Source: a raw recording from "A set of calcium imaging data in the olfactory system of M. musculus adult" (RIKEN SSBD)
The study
In vivo two-photon GCaMP imaging at several levels of the adult mouse olfactory system (sensory neuron cell bodies, their axon terminals in glomeruli, mitral/tufted cells), comparing activity during nasal airflow and during odors at several dilutions.

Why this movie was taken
It is one of a series pairing benzaldehyde or valeraldehyde with periodic or continuous airflow. Here the odor is benzaldehyde 1:100 with periodic airflow, one artificial sniff per 0.6 s (both inferred from file labels, the sniff period also from the series' signals). The signal is from mitral/tufted cells, inferred to be dendrites in glomeruli; GCaMP variant not recorded. Both panels show the same 509 x 24 µm strip, 0.66 µm per pixel. Top: fluorescence in gray, lightly smoothed. Bottom: dF/F against the 47-52 s mean, blurred 4 µm: black no change, red +30%, yellow +80%, white +150% or more, blue -25%, cyan -50%. 207 frames, 0.106 s apart, each the mean of 3 scans, cover 47.0 to 68.8 s of a 76 s recording. Stimulus times are not recorded; odor onset at about 54 s is inferred from other sampled trials. There is no motion or bleaching correction, and the detector offset was not subtracted. The recording was not chosen for its content and may be uneventful.

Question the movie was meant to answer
Does mitral/tufted cell calcium change with the odor or the sniff pulses, and if so where, when and in which direction?

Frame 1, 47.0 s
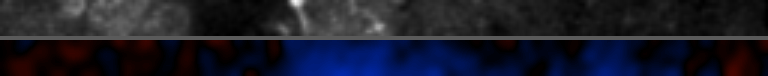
The tissue is the glomerular layer of the olfactory bulb, where mitral and tufted cells send apical dendrites into glomeruli to receive glutamate from sensory axons, each glomerulus typically serving one receptor type. Firing and synaptic input raise dendritic calcium, which GCaMP reports, while periglomerular and other inhibitory interneurons can hold it down. Many sensory neurons also respond to airflow itself, so sniffs can pace these cells without odor. The experiment asks what benzaldehyde adds to that pacing, and in which glomeruli.

Resting fluorescence shows two patches of textured neuropil, probably separate glomeruli, divided by a dim gap. The smaller one contains a bright, thin process, likely a dendrite, and beyond it lies a long stretch of dimmer tissue.

Before the inferred odor onset, the dendrites are not in a uniform state. Calcium signal across the smaller glomerulus sits moderately below its own 47-52 s average, with weaker dips extending into the dim tissue, while the larger glomerulus stays near its average with only noise-like speckle. Because that average would include any sniff-driven peaks, the dip probably marks a trough between pulses rather than active inhibition. Tissue movement could also contribute; the coming frames should show whether the dip recurs every 0.6 s.

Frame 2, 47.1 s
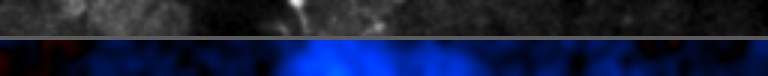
Calcium in the smaller glomerulus's dendrites is still falling: its signal drops from roughly 10-15% below average to 25% or more below in a tenth of a second, deepest in the neuropil beside the bright process. The dim tissue next to it falls less, and the larger glomerulus only slips slightly below its mean. A fall this quick and graded fits the decay after a sniff-evoked rise, as sensory input pauses, pumps and exchangers clear calcium and GCaMP releases it. The smaller glomerulus would then be the more strongly airflow-driven of the two, with more calcium to lose between pulses.

Feedback from periglomerular interneurons onto axon terminals and dendrites may speed the fall, but this signal cannot separate that from passive recovery. The bright process keeps its place and shape, arguing against a sideways shift, though a small change in focal depth remains possible. No rebound has yet appeared to confirm the sniff rhythm.

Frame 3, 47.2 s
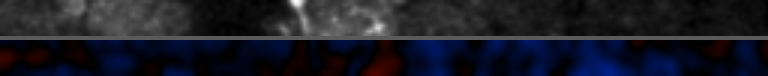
Calcium in the smaller glomerulus's dendrites has turned around. In about a tenth of a second the neuropil beside the bright process climbs from 25% or more below average back to roughly its mean, with a small patch at the far edge slightly above it. A rise this abrupt, confined to one glomerulus, is what a new volley of sensory input would produce: glutamate from the axons depolarises the mitral/tufted tufts, and calcium enters through synaptic receptors and voltage-gated channels. This supports reading the earlier dip as a trough between sniffs, although one rebound cannot establish the 0.6 s rhythm.

The dim tissue beyond stays mildly below average and the larger glomerulus barely moves, so the drive is not shared equally. The resting image brightens within the same neuropil while the bright process holds its place, arguing against a sideways shift; a brief focus change remains possible. Odor is not yet expected, so airflow is the likelier trigger.

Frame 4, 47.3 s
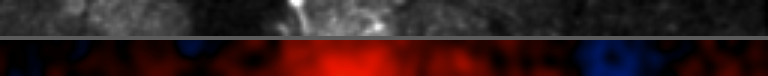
The sensory volley has now recruited the mitral/tufted tuft across the whole smaller glomerulus. Its calcium signal climbs from near its mean to about +20-30% within a tenth of a second, so the swing from the trough has taken only about 0.2 s. A rise shared across the neuropil suggests near-synchronous input: axons carrying the same receptor converge here, and gap junctions and glutamate spillover, known from other work to couple sister mitral cells, could help align their dendrites. External tufted cells may amplify the drive.

The dim tissue alongside rises more weakly, roughly 10-15%, with one patch farther out still below average; this could be sparse dendrites, weaker input or out-of-focus light from the active glomerulus. The larger glomerulus edges only slightly above its mean. The bright process stays put while the neuropil around it brightens, so calcium entry explains this better than sideways movement. Airflow remains the likelier trigger, pending a second pulse.

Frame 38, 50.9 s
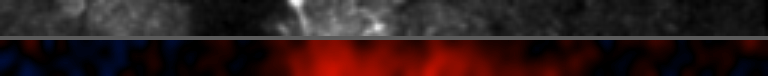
The mitral/tufted tufts of the smaller glomerulus are still cycling with the airflow, with no sign of fading or build-up. Around 50.7 s their calcium signal again bottoms out at 25% or more below average, and about 0.2 s later it is back to roughly +20-25%, close to the earlier peak. Trough and peak recur 3.6 s after the first pair, which is six 0.6 s sniffs. This strengthens the trough-between-pulses reading and suggests that receptor adaptation and presynaptic inhibition have settled into a steady balance with the drive.

The dim neighbouring tissue falls and rises in step, and now peaks at a spot of its own almost as strongly as the glomerulus. Stray light alone would hardly do that, so it probably holds sparse tufts, perhaps of another airflow-sensitive glomerulus. The larger glomerulus dips only slightly and returns near its mean; such unequal swings, with structures holding position, make shared tissue motion a poor explanation.

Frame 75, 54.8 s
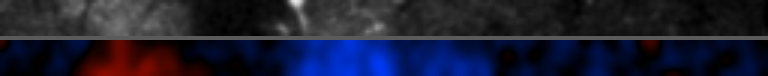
The mitral/tufted tufts of the larger glomerulus have begun to gain calcium out of step with the sniffs, probably the first sign of the benzaldehyde response. Until now these tufts only rippled by about 6% either way, slightly after the smaller glomerulus, and sat about 4-8% below their mean each time it reached a trough. At 54.8 s they instead average about +10%, up to about +15% in places, while the smaller one is in its trough. The timing follows the inferred odor onset, and the likely cause is odor binding to this glomerulus's receptor type, whose axons then release glutamate onto the tufts. One small rise cannot yet establish that.

The smaller glomerulus keeps its airflow rhythm: it peaks near +20-25% at 54.5 s and falls to about -20% by 54.8 s, on the 0.6 s schedule and within its earlier range. This trough therefore needs no odor-evoked inhibition. The neighbouring dim tissue falls with it, more weakly. The two glomeruli move in opposite directions while their structures hold position, which makes shared tissue motion unlikely; a local focus change remains possible.

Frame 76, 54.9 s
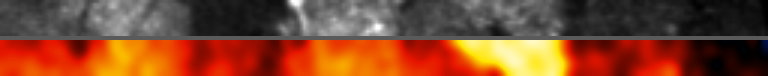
Benzaldehyde has probably now reached the epithelium in force, and mitral/tufted tufts of several glomeruli take up calcium within one tenth of a second. The strongest response comes from tissue that was dim and near its mean at 54.8 s. It jumps to about +110-130%, and textured neuropil with sharp borders appears there, so part of the stretch I read as sparse tufts is a third glomerulus with low resting fluorescence, from low calcium or little indicator. Its weak sniff ripple, only about 6% either way, followed by this surge suggests a receptor well activated by the odor and little driven by air; its dim baseline also inflates the percentage.

The part of the larger glomerulus nearest the gap climbs from about +10% to +55%, strengthening its odor reading, and its other side to about +35%. The smaller one swings from about -20% to +50%, steeper and higher than its earlier sniff peaks, so odor probably adds to its airflow drive. Weaker gains between glomeruli may be out-of-focus light or stray dendrites. The far end barely changes, arguing against a global brightness shift.

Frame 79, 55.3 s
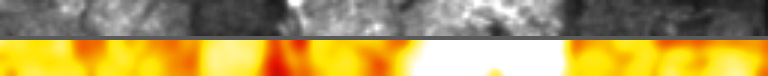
The benzaldehyde response has become strong and widespread, but the tufts join in sequence. Most of the calcium rise comes within a tenth of a second: by 55.0 s both original glomeruli approach +80% and the third exceeds +150%. Its side facing the smaller glomerulus passes that level at 55.1 s, perhaps from weaker input or later recruitment of sister tufts. These areas then level off, suggesting that sensory drive and calcium clearance are near balance, possibly helped by feedback inhibition; the display ceiling hides further gains in the third.

Tissue at the far end, flat at 54.9 s, climbs steadily to about +90-100% by 55.3 s. It therefore responds late rather than not at all, as expected of less sensitive receptors or indirect excitation, and the stagger still argues against a global brightness shift. The gap between the original glomeruli also gains about 100%, but its smooth, dim signal could be out-of-focus light over a low baseline. The smaller glomerulus slips only slightly, so its sniff trough is not yet evident.

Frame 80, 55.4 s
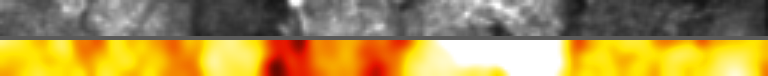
The smaller glomerulus's tufts are shedding calcium again, so input still arrives in pulses during the odor response. Their signal falls from about +60-80% to +30-55% in a tenth of a second, close to one sniff period after the 54.8 s trough. Even while falling it sits well above the earlier -25%, suggesting that benzaldehyde input lifts the floor while each pause still lets calcium drop. The pulses could come from airflow, from odor delivered in puffs, or both; calcium alone cannot separate them.

The third glomerulus also loses calcium: its side facing the smaller glomerulus drops below +150%, and its resting-image neuropil dims while its bright spots hold position. My earlier levelling-off was therefore brief there. A tuft that barely follows air can still follow pulses that carry odor, though one fall could also be early adaptation or feedback inhibition.

The larger glomerulus and the gap barely change, and the far end still creeps up to its peak near +95%, so sustained input, slower clearance or a later phase may hold their calcium up, and general dimming is unlikely.

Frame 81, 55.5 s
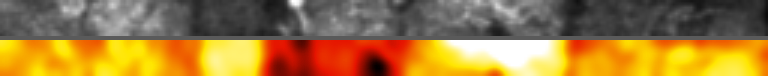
The smaller glomerulus's tufts are still losing calcium, falling from +30-55% to about +20-30%. At 55.5 s, eight sniff periods after the 50.7 s trough, this fits a trough on the earlier rhythm, though a rebound is needed to confirm it. A patch toward the third glomerulus, already lower, drops almost to its pre-odor mean while nearby structures hold position. Dendrites there may receive little sustained odor drive, or clear calcium faster.

The fall is now shared. The third glomerulus's near side drops to about +80%, and its core, masked by the display ceiling until now, slips below +150% and visibly dims. The far end eases from about +95% to +75%, the side of the larger area beyond the border to about +70%, and the adjoining neuropil hardly at all. A common pause in odor delivery would explain this, with slower or more sustained input where the fall is small; early adaptation or feedback inhibition could contribute.

The gap stays near +105% as both neighbours ease, weakening my stray-light reading: it probably has its own slower source, perhaps out-of-focus dendrites.

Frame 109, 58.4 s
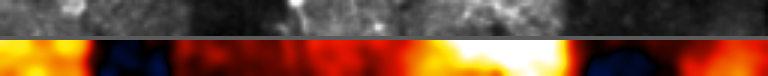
The odor response has split into tufts that keep their calcium high and tufts that give it up. The third glomerulus still peaks beyond +150% at its core, but that core dims by roughly 40% in every pause, and its near side cycles in step with the smaller glomerulus, which runs from about +70-75% down to only +10-20% every 0.6 s. Benzaldehyde is therefore probably still arriving in pulses, with mild adaptation: the smaller glomerulus's peaks have slipped from about +90% to just over +70%.

What I called the larger glomerulus now looks like two: beyond a sharp border, one side holds about +70-80% and ripples at 0.6 s, while its neighbour has fallen from about +75% to its mean and lost most of its ripple. Tissue just past the third glomerulus has fallen similarly, and the gap from +110% to about +15%. Receptor adaptation, fading transmitter release or growing inhibition from neighbouring interneurons could end the response selectively. In other work imaging glutamate and calcium together, declining or suppressed mitral/tufted responses mostly mirrored the glutamate input (PMC8059884), which favours the first two.

The far end has shrunk to peaks of about +40% that come about 0.15 s after those of the smaller glomerulus, so it follows the same pulses with a delay.

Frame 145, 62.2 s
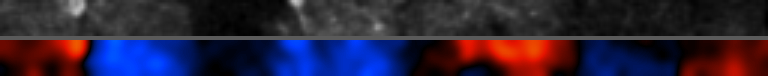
The benzaldehyde response has ended, and tufts that had held it give up calcium together. From about 60.9 s the third glomerulus, the smaller one and the sustained tissue beside the border all fall; the third drops from the +150% ceiling to about +30% within half a second. So synchronous a collapse suggests that odor delivery stopped. The smaller glomerulus then misses a beat: the sniff due near 61.2 s brings no rise, and its tufts sink to about -37% at 61.5 s, below the pre-odor troughs of about -25%. Weak cycles follow, peaking at -13% at 61.8 s with a trough near -32% at 62.1 s, so airflow drive persists but is reduced.

The adjoining glomerulus began slipping below its mean near 59 s, while odor was still driving its neighbours, and now sits at -20 to -25% with almost no sniff ripple. Adapted receptors or reduced transmitter release would explain both losses, with interneuron feedback possible; bleaching may contribute.

Residual excitation lingers elsewhere. The third glomerulus reaches about +35% at 62.1 s and the far end about +20%. The third now peaks when the smaller is at its trough, whereas they had cycled together, which suggests delayed input. A bright, rounded structure beside the border, possibly a tufted cell body, stays near +40% as its neuropil drains. The smaller glomerulus's bright process also dims in the trough, so a small focus shift remains possible.

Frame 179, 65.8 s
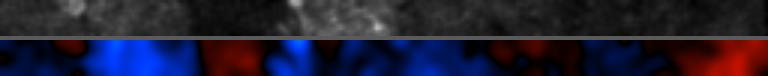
The odor excitation is nearly spent, and the smaller glomerulus's tufts are returning toward their airflow-only rhythm. Their sniff peaks have climbed from -13% just after the odor to about +13%, and their troughs have risen to about -20%, so each swing is roughly two thirds of its pre-odor size. Suppression there is therefore lifting, probably as receptors recover or interneuron inhibition wanes; a reversible change fits this better than bleaching.

The third glomerulus kept firing weak pulses out of step with the smaller one, strongest at about +43% near 62.7 s and shrinking with each sniff until it is within about 5% of its mean. Receptors still holding some odor, or released between sniffs from inhibition, could produce such a tail. The possible tufted cell body has drained slowly to about +6%, later than the neuropil beside it, which reached its mean near 63 s; somata often clear calcium more slowly than fine dendrites.

Two sites have not reset. The adjoining glomerulus stays at about -20 to -25% with hardly any sniff ripple, suggesting lost sensory drive or lasting inhibition, though local bleaching or focus drift could contribute. The far end keeps about +15-20%, perhaps from lingering odor or slow clearance.

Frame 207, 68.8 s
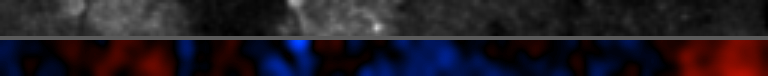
The adjoining glomerulus has come out of suppression, so its low calcium was not permanent. From about 66.2 s its tufts regain a 0.6 s rhythm that grows over several sniffs, from peaks of about -14% to +6% at 68.1 s and +16% at 68.7 s, with troughs still near -15 to -20%. The swing, about 10% either way, now exceeds its pre-odor ripple of about 6%. Bleaching cannot explain this. Returning sensory drive or waning interneuron inhibition could.

Its timing has changed, however. Before odor it rose almost with the smaller glomerulus; now it peaks when that one is in its trough. Out-of-step sniff locking could reflect input that arrives later in each cycle, or inhibition that lets the tufts fire only in the pauses. Structures do not shift sideways, though pulsed local focus change remains possible.

The smaller glomerulus runs from about +24% to -17%, with its peaks back at pre-odor height and its swing about four fifths restored, so its airflow rhythm has largely returned. The base of its bright process stays low, from lasting suppression or local drift. The third glomerulus stays near its mean, but the far end keeps about +15-20%, so its slow component, or baseline drift there, outlasts the odor response.

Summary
Mitral and tufted cells gather sensory input through dendritic tufts in glomeruli, and GCaMP reports the resulting calcium. Before odor, the smaller glomerulus's tufts cycled with airflow, from about -25% to +25% every 0.6 s (47.0-54.8 s), while other tissue rippled weakly. Around 54.8-54.9 s benzaldehyde probably arrived. A dim third glomerulus jumped past +150%, the others reached about +75-90%, and the far end followed by 55.3 s.

By 58.4 s the responses had diverged. The third glomerulus, one side of the larger area and the smaller glomerulus still pulsed with the odor, while the adjoining side and tissue beyond the third had fallen to their means; the adjoining side sank below its mean from about 59 s. Near 60.9 s the remaining responses collapsed together, probably as odor ended. The smaller glomerulus missed one sniff, sank to about -37% at 61.5 s, then recovered its rhythm to about four fifths of its swing by 68.8 s. The adjoining glomerulus stayed near -23% until about 66 s, then regained a rhythm nearly opposite in timing to the smaller one's.

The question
The movie answers clearly that dendritic calcium changes with sniff pulses, and that a large rise follows the inferred odor onset. Sniff coupling before odor is strong in the smaller glomerulus (about 24% either way), weaker in the adjacent dim tissue (14%) and slight elsewhere (2-6%). In a recording of the same strip under continuous airflow this rhythm is absent before odor, which ties it to the air pulses. During odor, however, that recording also cycles every 0.6 s, so the cycling seen here from 55 to 61 s may reflect pulsed odor as well as pulsed air.

From 54.8-55.3 s calcium rises across nearly the whole strip, most in the third glomerulus. Direction then depends on place: sustained pulsing, return to the mean, or later suppression. The cause is only partly answered. Stimulus times are inferred and there is no odor-free control. Recovery from suppression argues against bleaching, and sideways motion is negligible, but focus drift could affect slow changes.

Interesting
1. The adjoining glomerulus gave up its response by 58.4 s while tissue across a sharp border stayed near +70%; it then sat near -23% and recovered. With benzaldehyde under continuous airflow it again fell below its mean, reaching about -37% at the end without recovering. I am fairly sure of the divergence, unsure of the cause. In other work, suppressed mitral/tufted calcium nearly always accompanied reduced glutamate input (PMC8059884), favouring receptor adaptation or reduced release over direct inhibition. Imaging axon terminals and tufts together, with GABA receptors blocked, would test it.

2. Benzaldehyde left the glomeruli out of step. Before odor the adjoining glomerulus lagged the smaller one by about 0.05 s; after it they were nearly opposite, as was the third glomerulus for its first few sniffs. In the two valeraldehyde recordings with periodic air the adjoining glomerulus kept nearly its pre-odor timing. I am fairly sure of the phase change; delayed input or inhibition pacing the tufts could cause it. Repeated trials with recorded sniff times would test this.

3. Air sensitivity did not predict odor sensitivity: the third glomerulus rippled by only about 6% to air yet responded most. I am moderately sure; its low baseline inflates percentages.

4. The far end rose late and remained near +15-20% at 68.8 s. The same residue appears with benzaldehyde under continuous airflow but not in the valeraldehyde recordings, so lingering benzaldehyde or a slow circuit state is likelier than drift. Longer recordings with blank trials would help.

